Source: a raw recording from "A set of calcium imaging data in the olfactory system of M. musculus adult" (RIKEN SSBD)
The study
In vivo two-photon GCaMP imaging of the adult mouse olfactory system at several levels (sensory neuron cell bodies, their axon terminals in glomeruli, mitral/tufted cell dendrites and cell bodies), comparing activity during nasal airflow and during odors at several dilutions.

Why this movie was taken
It is trial 3 at airflow rate 50 (probably mL/min) in field posterior1 of the olfactory bulb, one of repeated trials in a series that also includes rates 100, 200 and 300. It images mitral/tufted cell dendrites in glomeruli of a living mouse; the GCaMP variant is not recorded. Both panels show the same 509 x 509 µm field (1.99 µm per pixel). Left, gray: fluorescence, fixed contrast. Right: dF/F against the mean of 0-9 s; black no change, red +30%, yellow +80%, white +150% or more, blue -25%, cyan -50%. 104 frames, 0.429 s apart, 0.0-44.2 s of a 45 s recording, shown as a 3-frame running mean. Airflow times are not recorded; onset near 13 s is only inferred from sampled trials of the series, and the end is unknown. No motion or bleaching correction; sniffs are not resolved, and fast flicker or banding may be aliasing. The recording was not selected and may be uneventful.

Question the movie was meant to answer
Does fluorescence in this field change during nasal airflow at this rate, and if so where, when and in which direction?

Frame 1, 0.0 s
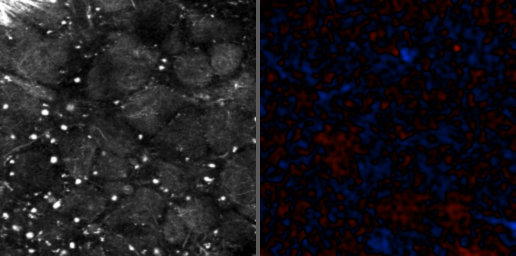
The field is the glomerular layer of the olfactory bulb, where the rounded, faintly fibrous territories, roughly 60-120 µm across, are glomeruli filled with the GCaMP-labelled dendritic tufts of mitral and tufted cells. Darker seams between them probably hold unlabelled juxtaglomerular cells and vessels. The compact bright spots could be labelled cell bodies, dendrites cut in cross-section or indicator-filled debris; one frame cannot decide.

From other work, sensory neurons expressing the same odorant receptor converge on one or a few glomeruli and release glutamate onto these tufts, and calcium entering the depolarised dendrites brightens GCaMP. Periglomerular and short-axon cells inhibit the tufts and the sensory terminals, so input can raise or lower dendritic calcium. Many sensory neurons also respond to mechanical force, so airflow without added odor may drive some glomeruli and, through inhibition, quieten others. This trial tests that at a low flow rate.

The network is now in its baseline period, probably before airflow. Most glomeruli sit near their own mean, with fine-grained noise, but one glomerulus-sized patch left of centre and others low in the field are slightly above it, and neighbours slightly below. This weak patchiness probably reflects spontaneous or breathing-linked activity, though slight tissue movement could contribute.

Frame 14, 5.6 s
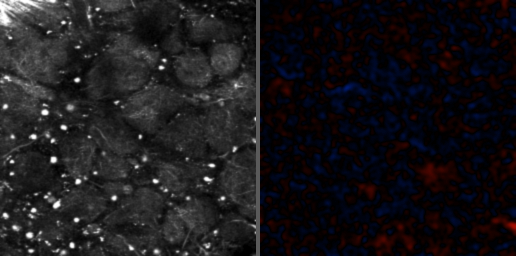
The glomeruli are still in the baseline period, and their tufts show weak, short-lived calcium fluctuations that do not all rise and fall together. A glomerulus low in the field stays above its mean until about 1.7 s, then dips below it by 3.9 s. Its neighbour up and to the right does the reverse, low early and slightly raised at 5.6 s. Because mitral and tufted cells of one glomerulus share sensory input and are electrically coupled (known from other work), such glomerulus-sized patches probably reflect local spontaneous or breathing-linked drive. The opposite timing of these two need not mean inhibition between them.

Much of the field also rises slightly near 2.6 s and falls by 3.9-4.7 s, which could be shared breathing-linked input, aliased by slow sampling, or a small focus shift. Thin processes in the seams and at the lower right edge also reverse sign; there, movement is as likely as dendritic calcium. All changes stay mostly below 30%, so a convincing airflow response must be larger or last longer.

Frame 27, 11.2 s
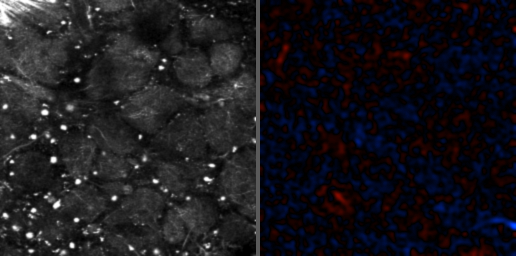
The glomeruli still show only small, brief fluctuations, with no sustained response before the inferred airflow onset. The glomerulus low in the field that was raised in the first seconds now stays at or slightly below its mean, while a separate dim territory just below it, low at the start, is raised by a few percent at 5.6-7.3 s and has faded by 8.6 s. The neighbour up and to the right fades by about 6.4-7 s. Tufts across the upper field are slightly raised at 7.3 s, then much of the left and centre dips at 8.6-9.4 s. By 10.3 s, parts of two glomeruli left of centre and toward the lower left rise and stay raised at 11.2 s. This shifting pattern fits spontaneous or breathing-linked input to individual glomeruli, with a weak fieldwide component that could be shared drive or focus drift.

The thin structure at the lower right edge switches from above to below its mean between 7.3 and 8.6 s, and one in the upper left reverses the other way by 10.3 s. Their narrow shape and opposite reversals favour slight tissue movement over dendritic calcium.

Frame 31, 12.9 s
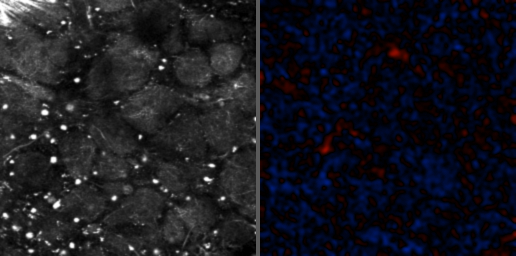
Just before the inferred airflow onset, the glomeruli still show no broad rise, and calcium in the lower half of the field sits slightly below its mean. The lower-left glomerulus, raised at 11.2 s, fades by 12.0 s, so that was another brief fluctuation.

Two small rises last longer. One, at the upper right margin of the large upper-central glomerulus, gathers into a compact patch and is still there at 12.9 s. The other, left of centre, shrinks from a diffuse patch to a short streak by 12.0 s, then extends as a thin curve by 12.9 s. Both cover only part of a glomerulus and stay near 30%. Local calcium entry into a few dendrites could produce them, but the narrow, curved second one also fits a process shifting into focus. Movement remains plausible because the thin structure at the lower right edge, below its mean until 12.4 s, is above it at 12.9 s. Neither rise can yet be tied to airflow, since both began earlier than the inferred onset.

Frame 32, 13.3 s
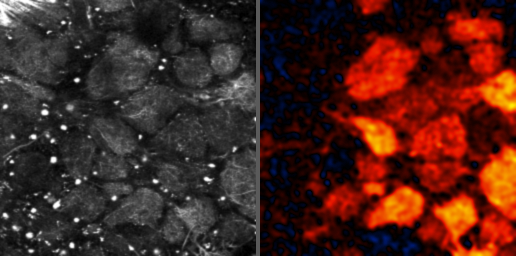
Mitral and tufted cell dendrites now respond together in many glomeruli, the first large calcium rise of the trial. It comes at the inferred airflow onset, so it was probably triggered by airflow, perhaps through mechanically sensitive sensory neurons releasing glutamate onto the tufts. Residual odor in the air stream or a coincident sniff could also contribute.

The response is selective. Tufts of the elongated glomerulus left of centre, two at the right edge and two low in the field rise by roughly 50-80%, while the large upper-central glomerulus and several others rise by about 30-40%. One right-of-centre glomerulus barely changes between active neighbours, and much of the left side stays near baseline. Rises that fill whole glomeruli and stop at their borders fit shared sensory input far better than movement. The low patch still below its mean was already so at 12.9 s, so it is not new inhibition. Frame averaging blurs the exact onset and probably understates the rise.

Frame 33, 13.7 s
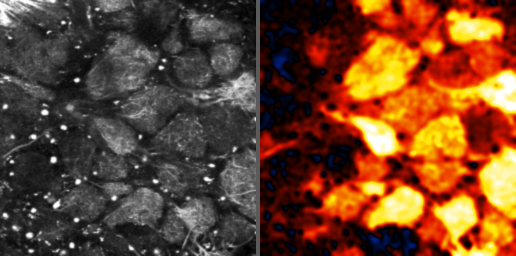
Mitral and tufted cell dendrites load with more calcium in the glomeruli that were already responding, and most of these rises roughly double in one frame. Tufts in the elongated glomerulus left of centre and at the right edge approach or reach 150%, and the large upper-central glomerulus reaches about 80-90%. Such proportional growth suggests near-simultaneous input of different strengths, probably from sensory axons driven by airflow. Frame averaging can also turn one abrupt rise into this apparent ramp.

Selectivity persists: the right-of-centre glomerulus stays weak, much of the left side remains near baseline, and a round upper-right glomerulus rises little further. Weaker sensory drive or local inhibition could explain these differences. The low patch remains slightly negative without clearly deepening, so new suppression is not evident.

Thin processes also brighten, including a tail from the elongated glomerulus and a curved strand joining a right-edge one. They are probably dendrites carrying the calcium signal; the isolated strand at the left edge could also reflect movement.

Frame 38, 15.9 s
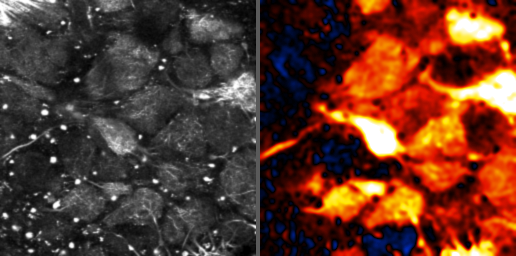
The responding glomeruli peak together at about 14.2-14.6 s, then separate into brief and sustained responders. The elongated glomerulus, the upper right-edge one and the one near the upper right corner stay near or above the 150% display limit, but their unclipped fluorescence shows that they too are already declining, the elongated one by only about a fifth from its peak and the upper-right one by about a third. The lower right-edge glomerulus falls from the display limit to about 50%, its low neighbour to about 20%, and the large upper-central tuft from about 120% to 50%. The broad lower-left tuft falls more slowly, from about 110% to 80%. Indicator decay alone would not spare some glomeruli, so input probably fades at different rates, through sensory adaptation or inhibition of tufts and sensory terminals; whether airflow continues is unknown.

The weak right-of-centre glomerulus rises to about 20% and returns, so it is not wholly silent. The left-edge strand brightens and lengthens toward the elongated glomerulus's tail, peaking near 15.0-15.4 s, slightly after the tufts, which makes dendritic calcium likelier than movement. Areas low in the field and on the left become slightly more negative, perhaps from inhibition, though the tissue is also starting to shift sideways by a fraction of a micrometre and focus drift remains possible.

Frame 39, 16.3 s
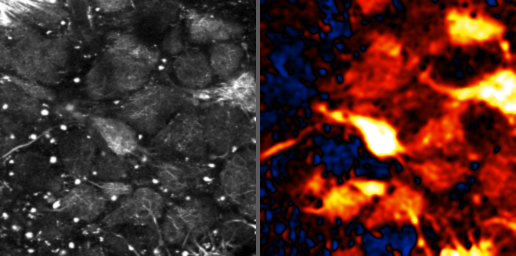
Calcium goes on falling in most responding glomeruli together, continuing the decline that followed the common peak. The tufts of the responding glomerulus right of centre and of the low one near the midline drop from about 60-75% to 35-50%, and the upper-central, lower-centre and lower right-edge tufts also weaken. The shared timing suggests a common fall in sensory drive, perhaps fading airflow input or adaptation of the sensory neurons, with calcium then being cleared from the dendrites. A slight focus change could add to it.

The strong responders fall too: the upper-right glomerulus slips to roughly 100% and the upper right-edge one begins to drop below the limit. The elongated glomerulus is still above the display limit, yet its unclipped fluorescence rise has already lost about a quarter of its peak, by less than a tenth per frame, so it declines with the rest but far more slowly.

Decay is uneven within glomeruli. A patch at the upper right margin of the upper-central tuft, where calcium rose before airflow, and the thin process leaving the low glomerulus stay brighter, as if some dendrites are driven longer.

The quiet glomerulus below and to the left of the elongated one dips to about 7% below its mean, which fits inhibition, or loss of scattered light from fading neighbours.

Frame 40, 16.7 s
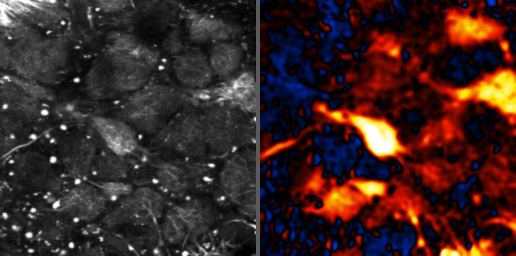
Calcium keeps draining from the mitral and tufted cell dendrites, and weakly driven glomeruli reach baseline first. The upper-central tuft falls from about 30% to 15%, the responding glomerulus right of centre roughly halves, and the glomerulus between them and the elongated one is back near its mean. The upper right-edge tuft drops below the display limit and the upper-right one to roughly 60-70%, losing over a third in one frame. The elongated glomerulus loses only about a tenth per frame, and its decline now shows directly as the saturated area shrinks inward from the margins. A decline this widespread fits fading sensory drive, with calcium pumped out of the dendrites.

The compact lower-left tuft, the left-edge strand and the upper-central margin patch also lose only about a tenth or less, and the broad lower-left tuft about a sixth, so some dendrites probably still receive input.

The round glomeruli below the upper-right responder slip slightly below baseline. Lateral inhibition could do this once their weak excitation fades, but a small focus shift or lost neighbouring light could too.

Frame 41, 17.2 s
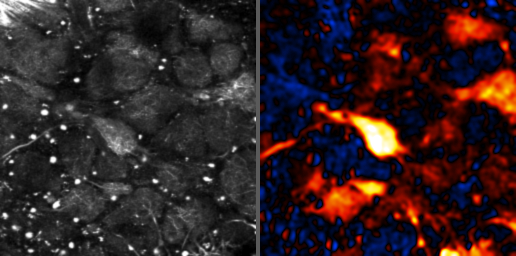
Calcium keeps clearing from the mitral and tufted dendrites, at clearly different rates. The upper right-edge tuft loses about 40% of its signal in one frame, to roughly 50%, with brighter patches inside, and the upper-right tuft falls to about 45%. The elongated glomerulus stays well above 100%, losing only about a tenth per frame as its saturated core shrinks. The same indicator and clearance should act in both, so its slower fall probably reflects longer sensory drive, although a very high calcium load or a nearly saturated indicator could also delay it.

The lower-left tufts dim somewhat faster than before, while the left-edge strand loses a little and the upper-central margin patch persists.

The glomerulus between the elongated one and the responding glomerulus right of centre is back at its mean, dipping below it in places, and the round upper-right pair also dip further. Inhibition outlasting excitation could produce this undershoot, but it is only about 5%, so focus drift or bleaching remains possible.

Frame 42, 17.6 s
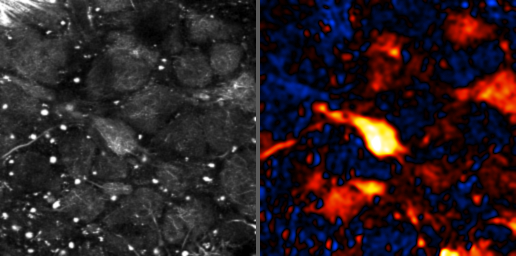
Calcium in the strong responders now seems to be running down mainly by clearance. The upper-right tuft has gone from about 100% at 16.3 s to 60-70%, 45% and now roughly 30%, losing about a third of what remains each frame. The upper right-edge tuft also falls again, to about 40-50%. Such a near-exponential decline, by a smaller amount each time, is expected once most sensory drive has stopped and dendrites pump calcium out while GCaMP releases it, although slowly fading input could look similar.

The elongated glomerulus still exceeds 100% and its saturated core shrinks only slightly, so it probably still receives input. The upper-central tuft has stopped falling at about 10-25%, and its margin patch and the left-edge strand persist.

The right-of-centre tuft weakens further, and slightly negative signal spreads through the glomerulus beside the elongated one. Lingering inhibition could cause this, but its shallow, widespread character also fits focus drift or bleaching.

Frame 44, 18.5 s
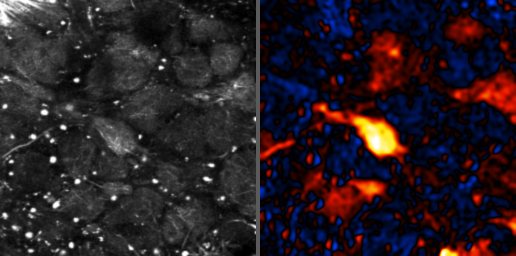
The glomeruli now separate more clearly into those simply clearing calcium and a few whose tufts are probably still driven. The upper-right and upper right-edge tufts keep running down, to about 16% and 24%, by smaller steps as expected for clearance. The glomerulus right of centre that had responded and the thin process low near the midline return almost to baseline.

The elongated glomerulus slows rather than stops: its core loses only about 7% of its signal in two frames, while its margins lose more and its tail about a third. Signal is thus contracting into the tuft, and its unclipped fluorescence slows too, so the display limit does not explain the persistence. Continuing sensory input is the likeliest reason, although an indicator near saturation could slow the fall.

The lower-left tufts split: the compact one drops from about 75% to 50% by 18.0 s and then levels off, while its broader neighbour keeps fading. They may therefore be separate glomeruli with different input. The upper-central tuft also holds at a low level.

The shallow negative signal now covers more of the area right of the elongated glomerulus, but inhibition and drift remain unresolved.

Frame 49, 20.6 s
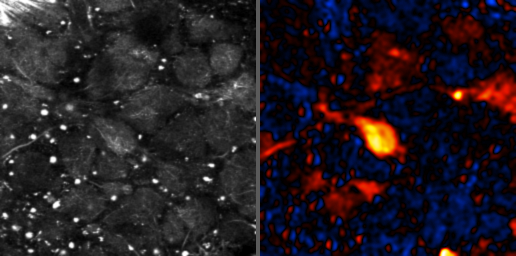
The elongated glomerulus's tufts, after slowing briefly to about 120% at 18.4-18.9 s, again lose calcium slowly: the saturated core disappears and most of the tuft settles near 80%. Other strong responders lost about a third of their signal per frame, so clearance alone should have been faster than this tenth per frame. Weakening but continuing sensory input fits best, though heavily loaded indicator could also slow the fall. The compact lower-left tuft holds until about 19.3 s, then drops to about 30%.

The upper right-edge tuft now stays near 23-25%, so pure clearance is too simple for it; some drive probably persists. At its inner tip, a compact spot climbs steadily from about 30-40% to 80-100% by 20.2 s while the surrounding tuft does not rise. This is probably late calcium entry into a cell body or thick dendrite: the sideways tissue shift had already stopped, and the same spot rises again at about this time in other trials at this rate. A slight focus change cannot be fully excluded, especially as a faint thin strand appears nearby.

Shallow negative signal spreads through the low right glomeruli, where inhibition and drift remain indistinguishable.

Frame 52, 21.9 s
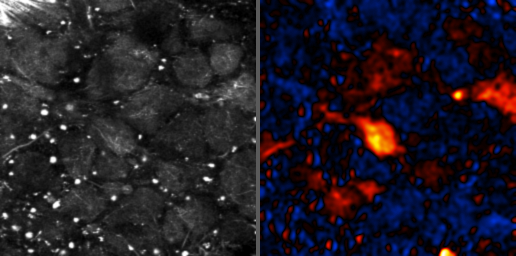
The elongated glomerulus's tufts keep losing calcium slowly, while a few other glomeruli gain a little, so weak input probably still reaches part of the field. The elongated tuft slips from about 80% to 60% in three frames, dimming from the margins with its brightest strip last. That is far slower than the third per frame lost by the earlier fast decayers, and fits waning but continuing drive, though heavily loaded indicator could still slow it.

A glomerulus below and to the right of it, near baseline at 20.6 s, rises from 21.0 s to only about 5-8%. The broader lower-left tuft recovers slightly, from about 12% to 17%, while the upper-central one stays near 10% or just below. The gains are rounded, glomerulus-sized patches, so a small renewal of sensory input, perhaps breathing-linked, is plausible. They are no larger than the baseline fluctuations, so spontaneous activity or drift is also possible.

The right-edge tuft holds, and its inner spot stops climbing and dims by about a quarter. The left-edge strand fades a little too. Shallow negative signal persists between responders.

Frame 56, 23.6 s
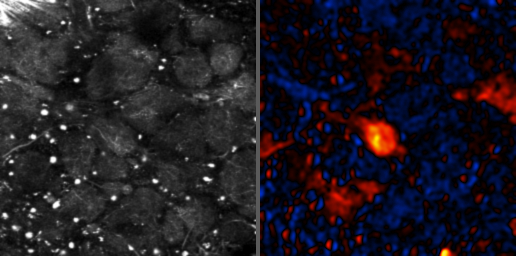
The late, weak activity is dying away, leaving a few tufts with slowly falling calcium. The glomerulus below and to the right of the elongated one is lost in the noise by 23.2 s, so its rise was a brief fluctuation rather than a renewed response, and the upper-central tuft also fades to scattered remnants. The elongated glomerulus hovers near 55-60% and slips to about 50%, its tail dimming more than its core, which fits input that is still waning. The lower-left tufts barely change.

At the right edge, the inner spot falls steadily from about 50% to 15-20%, while the adjoining tuft holds near 25% until 23.2 s and then loses about a third by 23.6 s, the first step down from its plateau. A local calcium transient in one cell body or thick dendrite would rise and clear as the spot does; a reversing focus shift fits less well, because the tuft beside it held steady.

The negative signal low on the right becomes shallower. Bleaching would not recover, so easing inhibition or focus drift is likelier there. A thin negative band in the upper-left seam grows clearer; its shape suggests movement.

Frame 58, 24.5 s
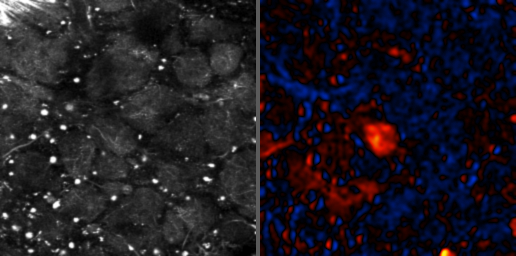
Sensory drive to the tufts that were still active now falls together. The upper right-edge glomerulus, which had stayed near 25% for about four seconds, falls to about 6% at 24.0 s and to its baseline by 24.5 s, and the spot at its inner tip fades with it. This loss is at least as fast as the third per frame seen in the early fast decayers, so calcium clearance was not the limit before. That supports persisting sensory input that has now mostly stopped. Inhibition could speed the fall, and a small focus change could add to it. The faint residues in the upper-right and upper-central tufts disappear at the same time.

The elongated glomerulus joins in: after hovering near 55-60%, it loses about a fifth of its signal per frame from 23.6 s and is near 35% by 24.5 s. A simultaneous step in such different glomeruli fits a shared loss of input, possibly the end of airflow, though nothing here records it. The compact lower-left tuft, the left-edge strand and the upper-central margin patch lose little, so the loss is not uniform; the margin patch also swung up and down before airflow, so it may partly reflect focus.

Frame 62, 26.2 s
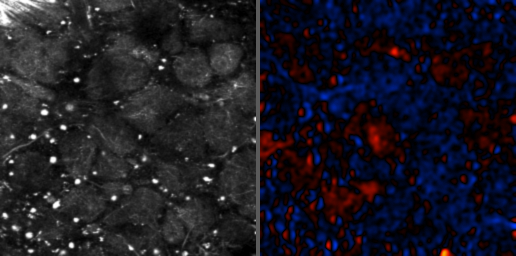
The elongated glomerulus keeps losing calcium at the faster pace that began near 23.6 s, suggesting that much of its remaining input has stopped. Its tuft more than halves in four frames, from about 35% to 15%, whereas the previous halving took six or seven. The outer side fades first, leaving a strip toward the left, so some dendrites may keep input longer or have more calcium to clear. Other tufts lost a third per frame against a fifth here, and at this low level indicator saturation is unlikely to explain the remaining slowness; weak, waning drive is likelier.

The compact lower-left tuft stays near 15%, so the loss is still not shared by all glomeruli.

As the responders fade, a quiet glomerulus left of centre, which had dipped during the response, rises to about 7% at 24.9-25.3 s and subsides again. The inner round upper-right glomerulus climbs out of its shallow dip to a few percent above baseline by 26.2 s. Release from inhibition could do this, as could weak breathing-linked input, but the changes are no larger than baseline fluctuations, and focus drift is possible because the thin negative seam at the upper left fades simultaneously.

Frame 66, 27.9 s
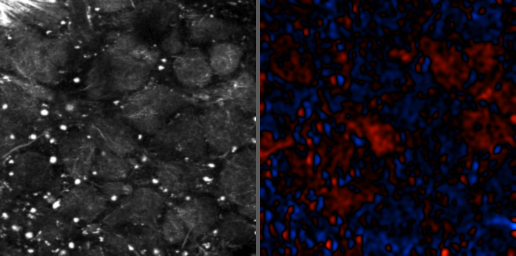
Several glomeruli gain a little calcium again, so weak excitatory input probably returns to part of the field. The round upper-right pair climbs steadily to about 6-8%, the weak right-of-centre glomerulus brightens by a few percent, and by 27.9 s the upper right-edge tuft and its curved strand recover from just below baseline to about 5%. The elongated glomerulus stops falling, reaching about 9% at 26.6 s and then holding at 10-13% as its signal spreads back across the tuft and toward the tail.

Some of these glomeruli responded strongly at onset, as expected if the same sensory inputs are weakly re-engaged, perhaps by breathing. The inner round glomerulus, only weakly driven then and slightly negative until 25 s, could instead be released from inhibition. The compact lower-left tuft and the upper-central margin patch fade meanwhile, so the gain is not a uniform brightening.

Negative signal across the centre becomes shallower, which easing inhibition or focus drift could cause. The narrow negative strand at the lower right edge still suggests some tissue movement.

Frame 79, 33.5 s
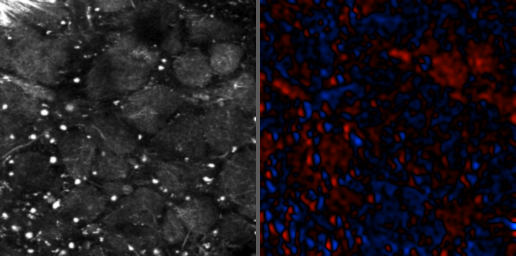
The tufts that carried the longest responses now clear most of their remaining calcium, so the response begun near 13.3 s is essentially over in the elongated glomerulus. It falls from about 11% to near baseline between 28.8 and 29.6 s, together with the right-edge tufts, while the left-edge strand dips to about 5%. This shared timing suggests a common loss of weak drive, and shows the renewed gain at 27.9 s was brief. The compact lower-left tuft follows by 30.9 s.

The inner of the two round upper-right glomeruli does the opposite, staying raised at about 7-13% throughout. Its outer neighbour fades by 30.9-31.8 s and returns to about 10% by 32.6 s, so the two probably receive separate input. The inner one was weakly driven at onset and then slightly negative, so late release from inhibition is possible, as is spontaneous or breathing-linked drive. Their independent timing argues against focus drift alone.

Weak patches elsewhere, such as one right of centre near 32.6 s, are no larger than baseline fluctuations. Narrow seams of opposite sign in the upper left suggest slight movement.

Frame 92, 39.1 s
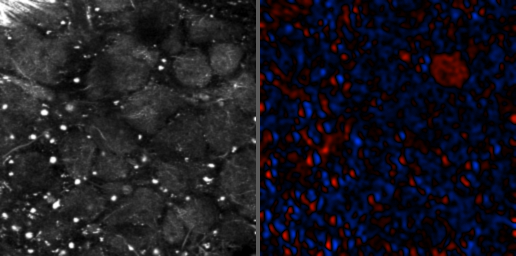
Activity now looks like the baseline again, with individual glomeruli switching on weakly and briefly at different times while most tufts stay near or slightly below their mean. The inner round upper-right glomerulus dims to about 3-4% by 34.3-35.2 s, climbs from 36.0 s to about 11% at 38.6 s, then eases slightly. Its outer neighbour has faded by 35.2 s and hardly takes part. A rise that fills one glomerulus and stops at its border fits input shared by its own mitral and tufted dendrites, and movement should have affected the touching neighbour too. This waxing and waning suggests intermittent excitation, spontaneous or breathing-linked, though a lasting release from inhibition could still raise the level on which it rides.

A glomerulus left of centre peaks earlier, at about 12-13% at 36.9-37.8 s, and is mostly cleared by 39.1 s, while a lower-left one flickers on only around 34.3 s. These staggered events are far smaller than the response at 13.3 s, so nothing here suggests a second airflow response. The shallow negative signal in the upper left deepens, then eases, as drift or inhibition could cause.

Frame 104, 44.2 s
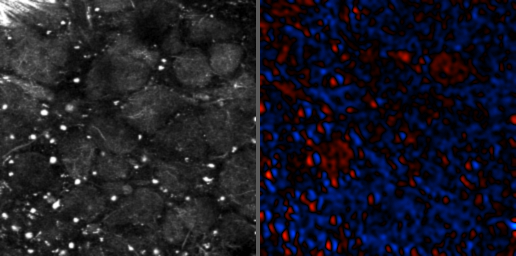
The glomeruli end the trial in baseline-like activity, with weak calcium rises passing through single tufts at different times. The inner round upper-right glomerulus holds near 7-9% until 40.8 s, then eases to about 3-6%. Left of centre, the fading remnant gives way from 42.5 s to a rise of about 5-6% that fills a rounded glomerulus by 44.2 s. Shared intermittent input, spontaneous or breathing-linked, could drive both. A fibrous patch in the upper left peaks near 17% at 41.6-42.9 s and fades, but dendritic calcium and movement are both possible there.

Compact spots across the field carry matching positive and negative sides, so the tissue has shifted slightly sideways since baseline, by about a micrometre; narrow signals, including the negative strand at the lower right edge, should not be read as calcium or inhibition.

For this trial, the clear response is the selective, excitatory one near 13.3 s, strongest for a few seconds and lasting over 15 s in some tufts. Suppression remains unproven, and one trial cannot establish airflow as the cause.

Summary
Each glomerulus pools glutamate from sensory axons, usually sharing one odorant receptor (known from other work), onto a common set of mitral and tufted dendrites, where GCaMP reports calcium. Until about 13 s these tufts showed only weak, unsynchronised fluctuations, probably spontaneous or breathing-linked. At 13.3 s many glomeruli were excited together, peaking near 14.2-14.6 s. Responses filled whole glomeruli and differed between neighbours: several passed the 150% display limit, the elongated one reaching roughly 240% judged from its unclipped fluorescence, while one right-of-centre glomerulus gained about 20% and much of the left side changed little.

Calcium then cleared at different rates. Most tufts fell strongly by 17.6 s, but the elongated glomerulus lost only about a tenth per frame and stayed above 100%, probably because weaker sensory input continued, although heavily loaded indicator could also slow its fall. From 23.6 s the elongated and upper right-edge tufts dropped faster together, as expected if shared input stopped. The elongated one was near baseline by 29.6 s; the compact lower-left tuft followed by 30.9 s. Baseline-like activity then returned, with weak rises in single glomeruli to the end. The tissue shifted sideways by under a micrometre, mostly between 14 and 18 s, so narrow negative signals cannot be read as inhibition.

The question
The movie answers this largely. Fluorescence does change, clearly and mainly upward: frames at 13.3-14.6 s show a large rise in many glomeruli, strongest in the elongated one left of centre, the right-edge pair, the upper-right one and those low in the field. Frames at 17.6 and 24.5 s show its uneven decay, lasting over 15 s in the elongated glomerulus. No large decrease appears; the best candidate is a quiet glomerulus left of centre that dips about 7% at 16-17 s. Three other trials at this rate start at 13.3-13.7 s with nearly the same pattern, and the upper right-edge tuft falls near 24 s in each, so the response is reliable and locked to the trial, with a drive that probably lasts about 10 s. Attribution to airflow remains inferred because its onset and end are not recorded, and residual odor in the air stream could contribute. Flow dependence cannot be judged from this rate alone.

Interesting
First, response size did not predict duration: the upper-right and elongated glomeruli peaked at roughly 220% and 240%, yet by 17.6 s the first was near 30% and the second still above 100%. Glutamate input to tufts varies in duration between glomeruli and closely tracks their calcium, with little contribution from presynaptic inhibition to its timing in earlier work [PMC8059884], so adaptation of the sensory neurons is a good candidate. I am confident of the difference, not the cause; imaging glutamate and dendritic calcium together would test it.

Second, a glomerulus left of centre, slightly active at 0.0, 37 and 44.2 s, did not respond at 13.7 s and dipped at 16-17 s. The dip recurs in the other trials at this rate (about 4%) and reached 15-20% in one trial at rate 300, while the sideways shift was similar, so genuine suppression of its tufts or of its sensory input is plausible. I am moderately sure; more trials across rates with respiration recording would help.

Third, the left-edge strand brightened, extended toward the elongated glomerulus's tail, peaked slightly after the tufts and outlasted most of them. It could be a dendrite of a cell serving that glomerulus. This is tentative, since movement may contribute; a motion-corrected stack or single-cell dye filling would trace it.

